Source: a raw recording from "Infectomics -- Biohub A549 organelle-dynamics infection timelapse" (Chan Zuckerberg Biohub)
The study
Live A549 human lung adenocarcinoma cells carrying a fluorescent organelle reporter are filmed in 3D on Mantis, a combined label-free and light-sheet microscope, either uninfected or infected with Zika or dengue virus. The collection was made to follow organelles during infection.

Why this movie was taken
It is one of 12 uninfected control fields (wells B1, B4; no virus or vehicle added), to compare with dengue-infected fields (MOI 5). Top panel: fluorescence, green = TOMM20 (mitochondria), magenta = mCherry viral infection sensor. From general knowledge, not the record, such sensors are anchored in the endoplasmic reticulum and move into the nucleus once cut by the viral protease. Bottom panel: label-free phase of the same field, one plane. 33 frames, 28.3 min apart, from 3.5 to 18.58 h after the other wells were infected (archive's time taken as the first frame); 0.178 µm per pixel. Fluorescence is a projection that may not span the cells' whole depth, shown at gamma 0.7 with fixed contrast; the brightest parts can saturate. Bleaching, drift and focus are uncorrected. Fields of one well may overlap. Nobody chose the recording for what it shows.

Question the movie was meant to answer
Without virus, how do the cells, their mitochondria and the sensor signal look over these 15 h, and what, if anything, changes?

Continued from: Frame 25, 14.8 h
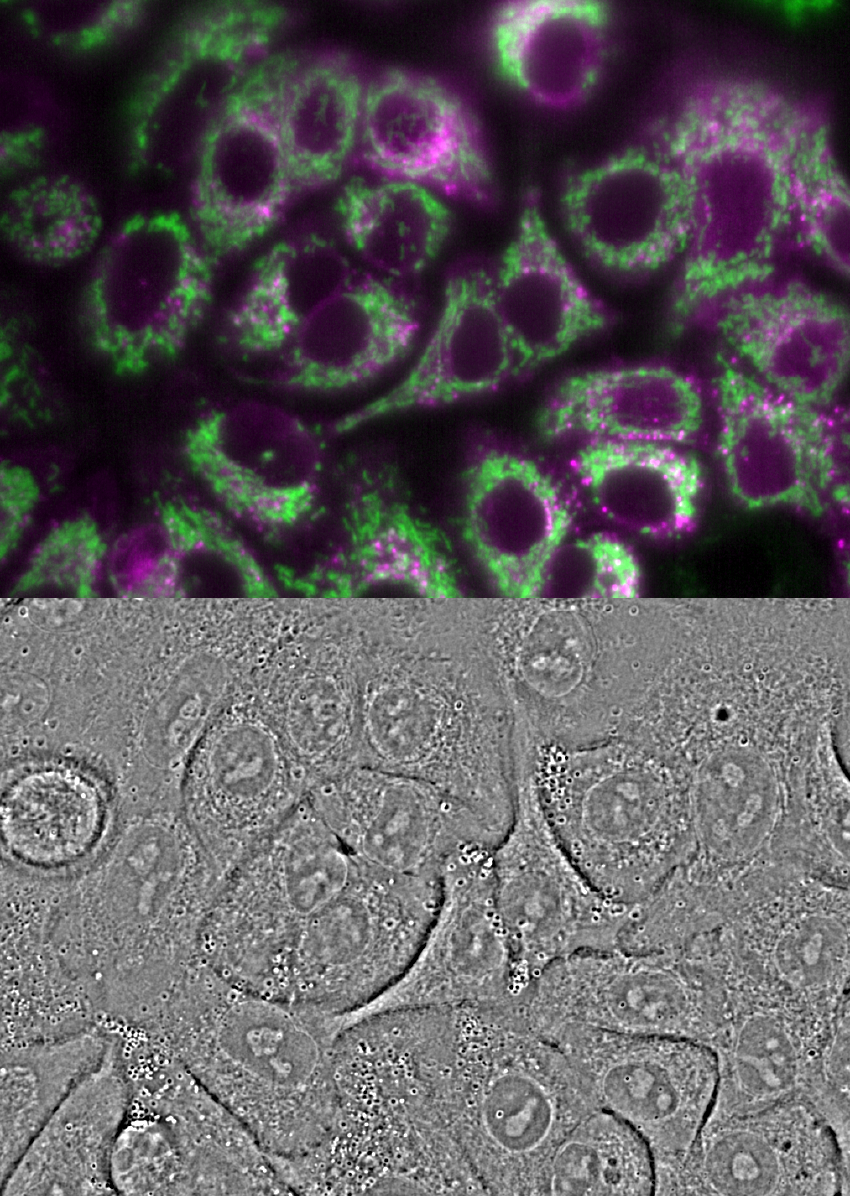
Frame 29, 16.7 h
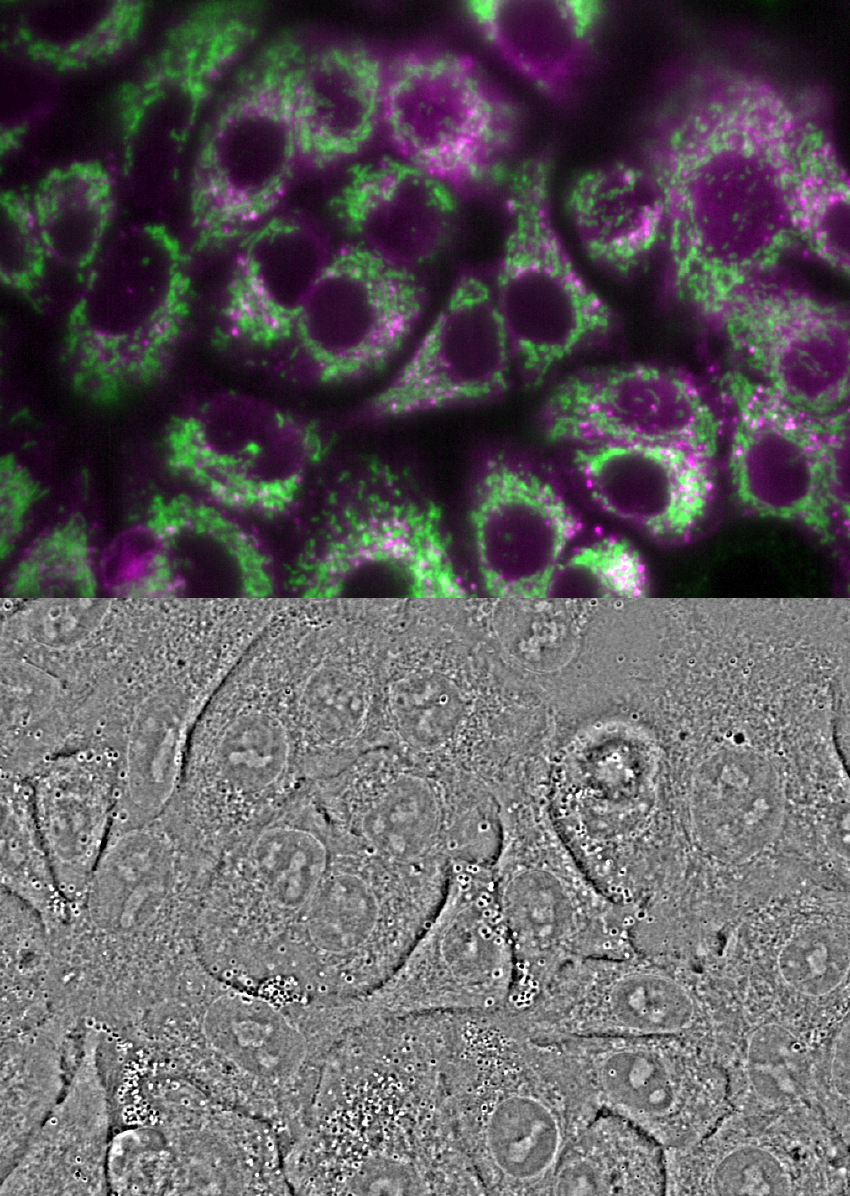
Two more cells have entered or finished division, so proliferation continues in the crowded layer. The left-margin cell was indeed mitotic: it had split by 15.3 h, and by 16.7 h two angular daughters lie side by side, with mitochondria gathered around clear nuclei. The granule-rich cell beside the largest nucleus stayed flat until 15.3 h, then was round with scattered mitochondria at 15.8 h. At 16.2 h it was oval, and by 16.7 h a thick rounded body partly overlaps a nucleus-like region. It has probably divided, perhaps with its daughters at different heights, but two separate cells are not clear.

In the central pair, one cell withdrew its long tail and the mitochondria within it, becoming triangular, probably through actomyosin contraction as neighbours shifted. The lower compact cell kept small dark bodies until about 15.8 h, so its inclusion cleared more slowly than its partner's.

The wedge-side daughter's sensor focus spread around its nucleus after 15.8 h. The haze over that nucleus strengthened slightly but stayed well below its own cytoplasm. That favours membrane redistribution, though focus also drifted. The lower-left round cell remains undivided, and other interphase nuclei show no sustained sensor gain.

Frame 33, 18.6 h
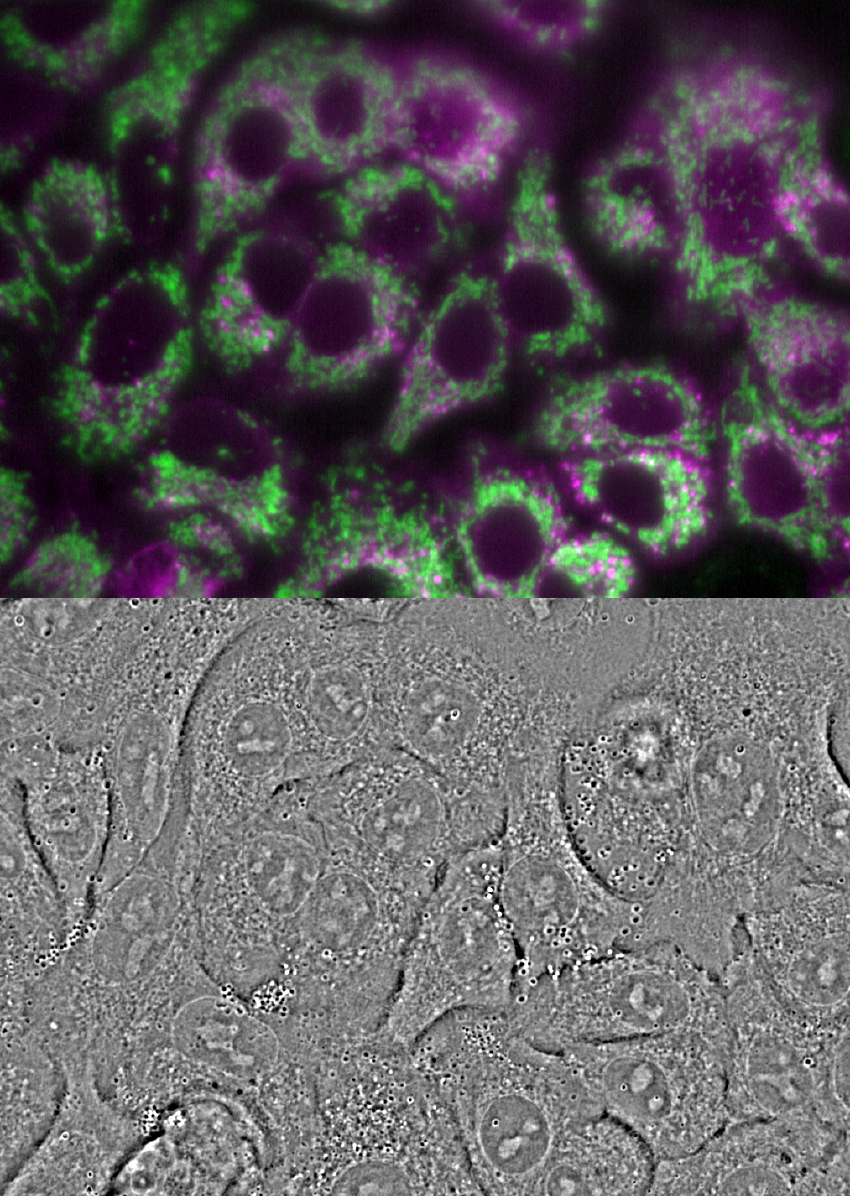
The layer is still proliferating as the film ends. The cell beside the long-compact lower-left round cell was flat, with mitochondria around its nucleus, until 17.2 h. By 17.6 h it had rounded and its mitochondria were scattered as grains, so it probably entered mitosis. By 18.1 h its mitochondria seem to form two bands with a cleft between them, and by 18.6 h a small cluster, perhaps a daughter, sits beneath the one-sided cap of the cell above, whose lower border it seems to indent. Two daughters are not resolved, and the round cell itself keeps its sensor concentration, though weaker.

The granule-rich cell's division remains probable: a flat nucleus-like region appeared beside the thick body by 17.2 h. That body has not flattened in two hours. Through 17.6 h it showed little mitochondrial signal where it overhung the layer, so it may be a sister lying above the imaged depth, or a body detaching or dying; the film cannot say which.

The triangular cell's process swung as its contacts shifted. Most interphase nuclei still show no sensor gain, and in several followed from the start the haze has roughly halved, partly because less out-of-focus signal now overlies them. In a dengue-infected field on the same scale, most nuclei are by now filled with sensor, several-fold brighter. Softer mitochondria at 18.1 h reflect focus. Thus rounding, fragmentation and capped networks all occur here without virus.

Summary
These A549 cells behave as a growing epithelium: they spread over bare substrate, divide, and rebuild their layout after each division. Bordering cells, probably driven by actin lamellae, covered the left gap by about 8.7 h, and by 14.8 h new daughters had helped close the last wedge; bare substrate fell from roughly 9% of the field to under 0.5%. Five divisions are well supported (about 6.3, 6.8, 7.7, 13.4 and 15.3 h); two more are probable (from 15.8 and 17.6 h). Dividing cells rounded and their TOMM20-marked mitochondria dispersed, as short tubules in some and as grains in others. Most daughters flattened within one to two hours, with mitochondria back around clear nuclei. Microtubules and adhesions probably drive this recovery, but neither is labelled.

Most interphase cells kept perinuclear networks and sensor puncta. Two compact cells had mitochondria on most sides of their nuclei at first, drew them into one-sided caps by about 7.7 h, and gained dark inclusions (lower cell from 6.8 h, upper from about 10 h). The upper inclusion vanished by 13.9 h and the lower dwindled until about 15.8 h, as both cells flattened. One lower-left cell, round by 11.0 h, never visibly divided. No cell was clearly seen to die.

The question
The movie largely answers this for one field. Without virus, the cells remain proliferative, mitochondria mostly surround the nuclei, and the sensor stays largely cytoplasmic with faint nuclear haze; 3.5, 11.0 and 18.6 h show this. The main changes are closure, crowding and mitosis: compare the gaps at 3.5 and 6.8 h with the sealed layer at 14.8 h. Rounding, mitochondrial fragmentation, caps and vacuole-like inclusions therefore do not by themselves indicate infection. Haze over followed nuclei stayed level or fell, in several by about half, and field-average TOMM20 and sensor brightness showed no steady decline; because bleaching and focus are uncorrected, these trends are approximate. The haze is mostly sensor, since cells lacking it show almost none. In one dengue field most nuclei had filled with sensor by 13.4 h and were about four to eight times brighter than typical control nuclei by 18.6 h, consistent with another ER-anchored reporter that entered nuclei from about 8 h of dengue infection (PMC9640912). Strong nuclear filling therefore separates the conditions better than cell shape or mitochondrial layout. One field cannot give control frequencies.

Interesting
1. The compact pair's inclusions grew and cleared while their mitochondria were capped. This could be reversible vacuolation under poor adhesion. The reversal is clear; the inclusions' identity is not. LAMP1, dextran and lipid dyes would identify them.

2. A bright sensor patch lay in the lower-left area from 3.5 h and ended up in the mitochondria-poor centre of the round cell, near the lower edge of the dengue nuclear range; the wedge-side daughter had twice her sister's cytoplasmic sensor from 13.9 h. Her mother's sensor was already one-sided, so unequal inheritance of reporter-bearing membrane is likely there; the round cell is unexplained. Either could mimic a positive sensor. A nuclear dye with full-depth 3D imaging, plus an uncleavable sensor, would separate overlying reporter from true nuclear entry.

3. The thick body beside the granule-rich cell did not flatten for about two hours in the sealed layer, whereas most earlier daughters flattened faster. Crowding may delay re-spreading, or the body may be detaching or dying; this is one uncertain case. Tracking many divisions at different seeding densities, with chromatin and cell-death markers, would test it.

